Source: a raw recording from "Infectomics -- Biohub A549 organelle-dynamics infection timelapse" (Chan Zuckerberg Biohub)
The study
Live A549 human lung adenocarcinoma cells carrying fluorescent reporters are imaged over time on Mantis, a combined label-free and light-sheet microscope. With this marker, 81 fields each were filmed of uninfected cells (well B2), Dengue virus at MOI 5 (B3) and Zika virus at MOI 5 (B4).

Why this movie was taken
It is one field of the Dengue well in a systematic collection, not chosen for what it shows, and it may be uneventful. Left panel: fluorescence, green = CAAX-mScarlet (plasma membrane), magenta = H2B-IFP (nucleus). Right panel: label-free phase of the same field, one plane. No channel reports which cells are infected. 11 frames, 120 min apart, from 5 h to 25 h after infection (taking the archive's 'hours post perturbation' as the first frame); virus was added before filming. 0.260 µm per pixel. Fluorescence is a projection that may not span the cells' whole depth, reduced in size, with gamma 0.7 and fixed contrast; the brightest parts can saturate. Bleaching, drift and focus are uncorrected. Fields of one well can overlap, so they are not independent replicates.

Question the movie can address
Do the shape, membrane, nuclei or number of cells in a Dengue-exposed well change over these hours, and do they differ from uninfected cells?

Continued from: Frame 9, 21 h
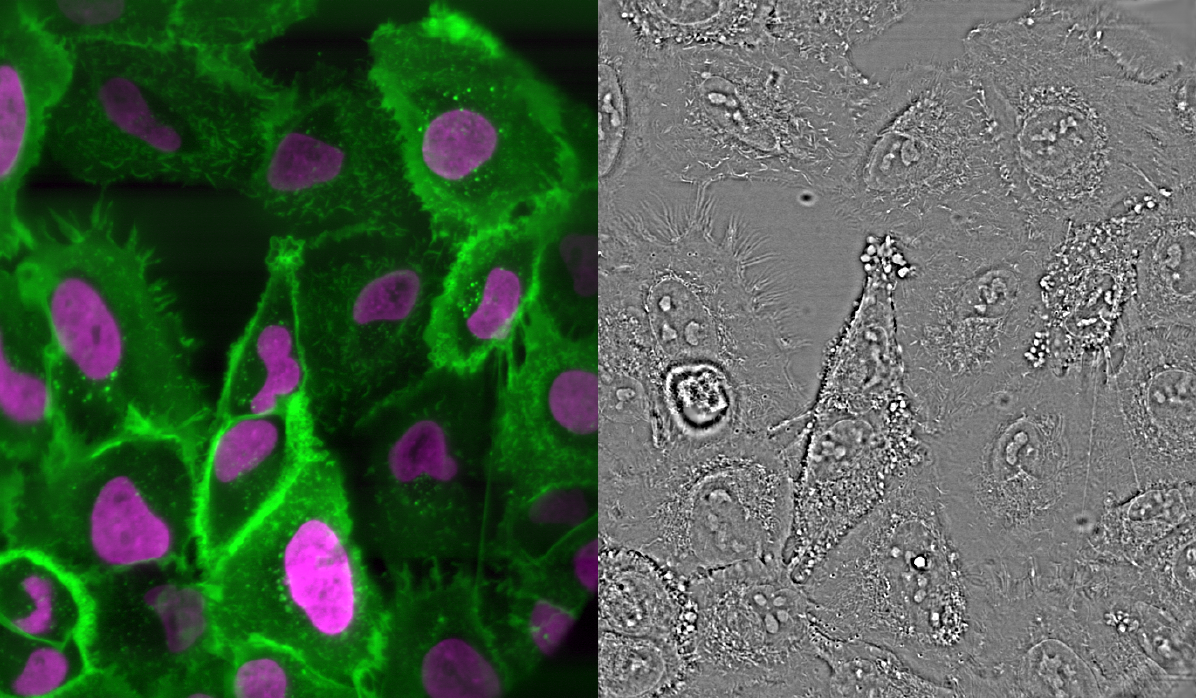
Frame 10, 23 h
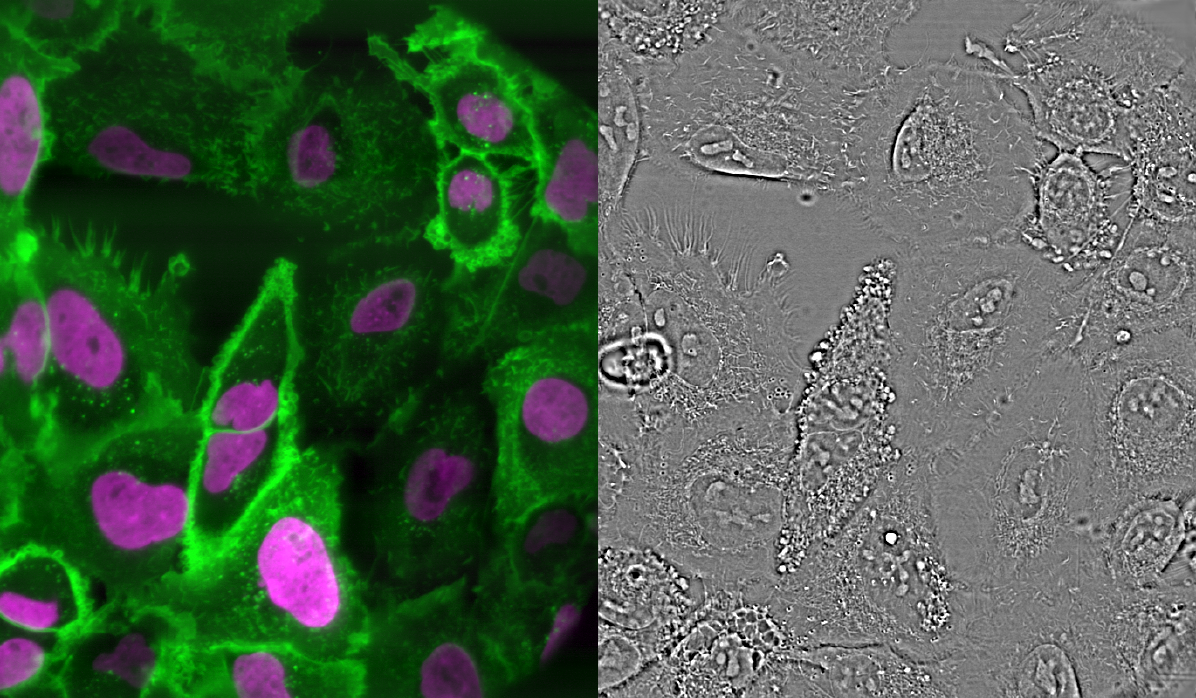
Mechanical load on the nuclei seems to be shifting as cells move. In the elongated pair, the upper nucleus has gone from three lobes to a notched, compact body pressed against the shared membrane, while its smooth partner has become tapered and kinked. The formerly budded nucleus is deeply folded again, so that deformation is recurrent too.

At upper right, the large spread cell has been replaced by a compact pair with a bright shared CAAX border and smaller, similar nuclei. It has probably divided: each nucleus carries roughly 40-50% of the H2B signal of the one they replaced, as chromatin shared between daughters should. Its blebbing neighbour seems to have moved to the right edge, where fibres trail back toward its earlier place. No mitotic figure was caught, so a contracted cell joined by a neighbour is less likely but not excluded.

The corpse has shifted left and now overlies two neighbouring cells. They probably dragged it, but engulfment cannot be excluded. At lower left, a weakly labelled cell has gained a honeycomb of round phase profiles, either vacuoles or clustered blebs. Stress or infection could cause this, but neither is established, and no new death is clear.

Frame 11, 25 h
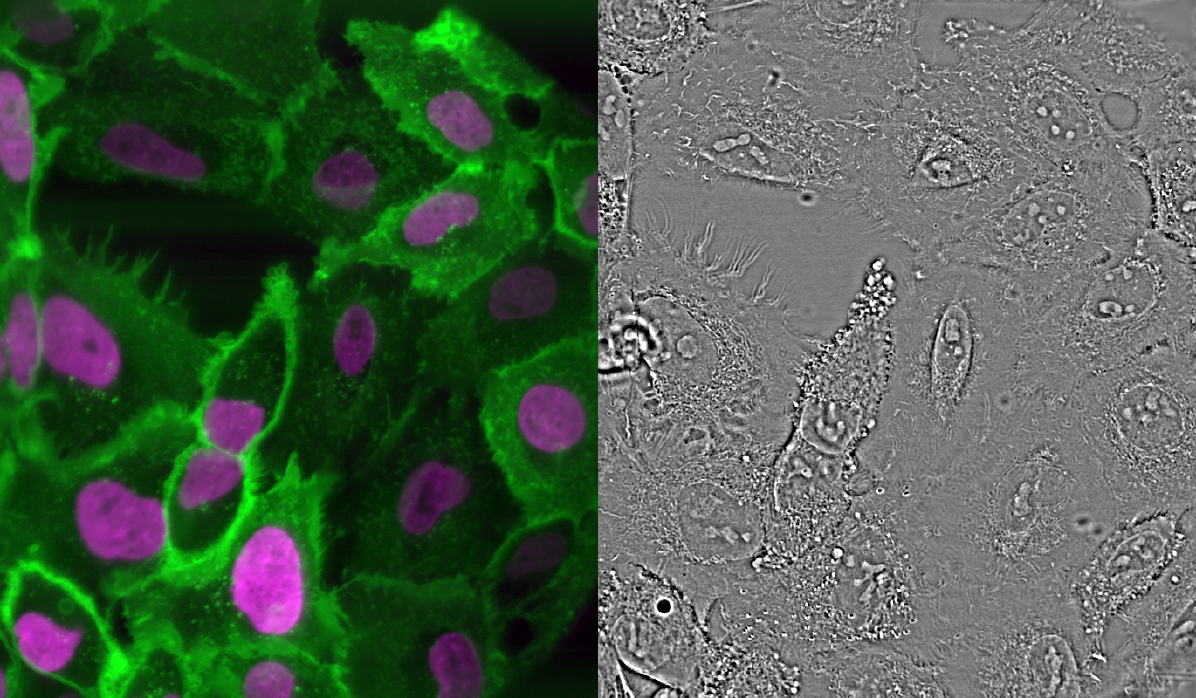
The compact pair at upper right has spread into two broad cells with similar, larger nuclei and clear nucleoli, much like daughters flattening after mitosis. With the blebbing neighbour apparently still at the right edge, this favours the division proposed at 23 h. It isn't proof, because contracted cells here also respread.

The elongated pair is probably sliding apart end to end: their broad contact has shrunk to a narrow waist, leaving the lower cell a compact oval and the upper one tapering to a blebbed tip. The upper nucleus has lost its notch but looks blocky against the waist, so local squeezing probably still shapes it.

The honeycomb at lower left is no longer evident, so it was transient or has moved away. The nearby contracted cell now holds or carries a CAAX-ringed sphere, perhaps a vacuole or engulfed material. The corpse persists among its neighbours.

By 25 h most cells remain attached and motile. Three uninfected fields examined over the same hours show no such coarse-blebbed corpses, whereas two other Dengue fields do, so the two probable deaths here may be part of a virus effect; without an infection marker they still cannot be assigned to Dengue individually.

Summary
A549 cells balance adhesion to their substrate and neighbours against actomyosin contraction, so they alternate between spreading, crawling and drawing in. CAAX-mScarlet shows this cell-surface remodelling, and H2B-IFP shows nuclear deformation and chromosome condensation. Dengue's replication sites in the ER are unlabelled.

From 5 h most cells were spread and motile, though one compact cell already blebbed and a probable apoptotic remnant lay against a neighbour that seemed to hold its granules by 7 h. At 7 h one cell was in mitosis; by 9 h two spread cells, each with about half the parent's H2B after allowing for bleaching, were probably its daughters. At 7 h one partner of a pressed pair pulled away and blebbed beside the compact cell; these two flattened together at 9 h, then parted and blebbed again at 11 h. Neighbours partly closed the central gap by 13 h, and a smooth, probably tensed edge bordered it at 15 h. One cell contracted and blebbed at 17 h; it and a second cell probably died by 19 h, leaving only small H2B spots. One corpse persisted among moving cells, while the other body disappeared. A second division is likely between 21 and 23 h. At 25 h most cells remained attached, with intact nuclei.

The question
Shape, membrane and nuclei do change in this field: blebbing recurs (5-7, 11, 17 h), spread cells contract and respread, and nuclei fold and partly recover (11-25 h). Many of these changes reverse, and there is no progressive, field-wide damage. One mitosis (7 h), one probable division (by 23 h), one probable death before filming and two at 19 h are the main evidence for turnover. Visible nuclei number roughly 20 at both 5 and 25 h, but cells cross the field edges, so this does not measure growth.

Compared with three uninfected fields, the clearest difference is death. Tight balls of coarse blebs appear at 19-25 h in this and two other Dengue fields, and in none of the uninfected fields. Highly textured, refractile areas (blebs, corpses and contracted edges) reach 4-7% of each Dengue field in those hours, against at most 0.8% in uninfected fields at any time. This field also blebs more early on (up to 2.8% at 7 h), but one other Dengue field does not. Nuclear counts and sizes show no consistent difference, and uninfected cells also divide, contract and have notched nuclei. This suggests more death in the Dengue well, but it is one well per condition and six fields, those of one well may overlap, cell density varies, and no marker shows which cells were infected. In other work Dengue-induced death of A549 cells became prominent by 48 h [PMC3817122], so any effect here would be its early edge.

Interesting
1. Nuclear hollows often contain CAAX puncta (9-17 h). The two clearest examples are probably the daughters of the 7 h mitosis, whose H2B levels stay matched afterwards, and their parent's nucleus was indented at 5 h. A compact Golgi gathered around the centrosome is typical of G1 in other human cells [PMC7290758], so such a cluster, with squeezing by neighbours, could indent a soft nucleus. I am confident of the deformation, moderately of the association and unsure of the cause. Uninfected cells here also have notched nuclei, so virus is not required. Imaging Golgi, centrosome, lamin and ER markers in 3D, with and without virus, would test it.

2. Blebbing is reversible in some cells, yet the cell that blebbed at 17 h probably died by 19 h. Blebbing alone may therefore be a poor sign of death, whereas coarse balls with scattered H2B spots may be a better one. I am moderately confident, given the two-hour gaps. Imaging every few minutes with caspase and membrane-integrity reporters, with and without ROCK inhibition, would separate contraction from death.

3. The cell with the brightest H2B probably engulfed an apoptotic remnant: H2B fragments lay beside its nucleus at 5 h, and refractile granules then stayed near the nucleus through 25 h. Confidence is moderate, because material on top of the cell would look similar. The later corpse (21-25 h) may be dragged or engulfed, and the CAAX-ringed sphere at 25 h may be an unrelated vacuole; confidence in engulfment there is low. 3D imaging with phosphatidylserine and lysosomal markers would test it.

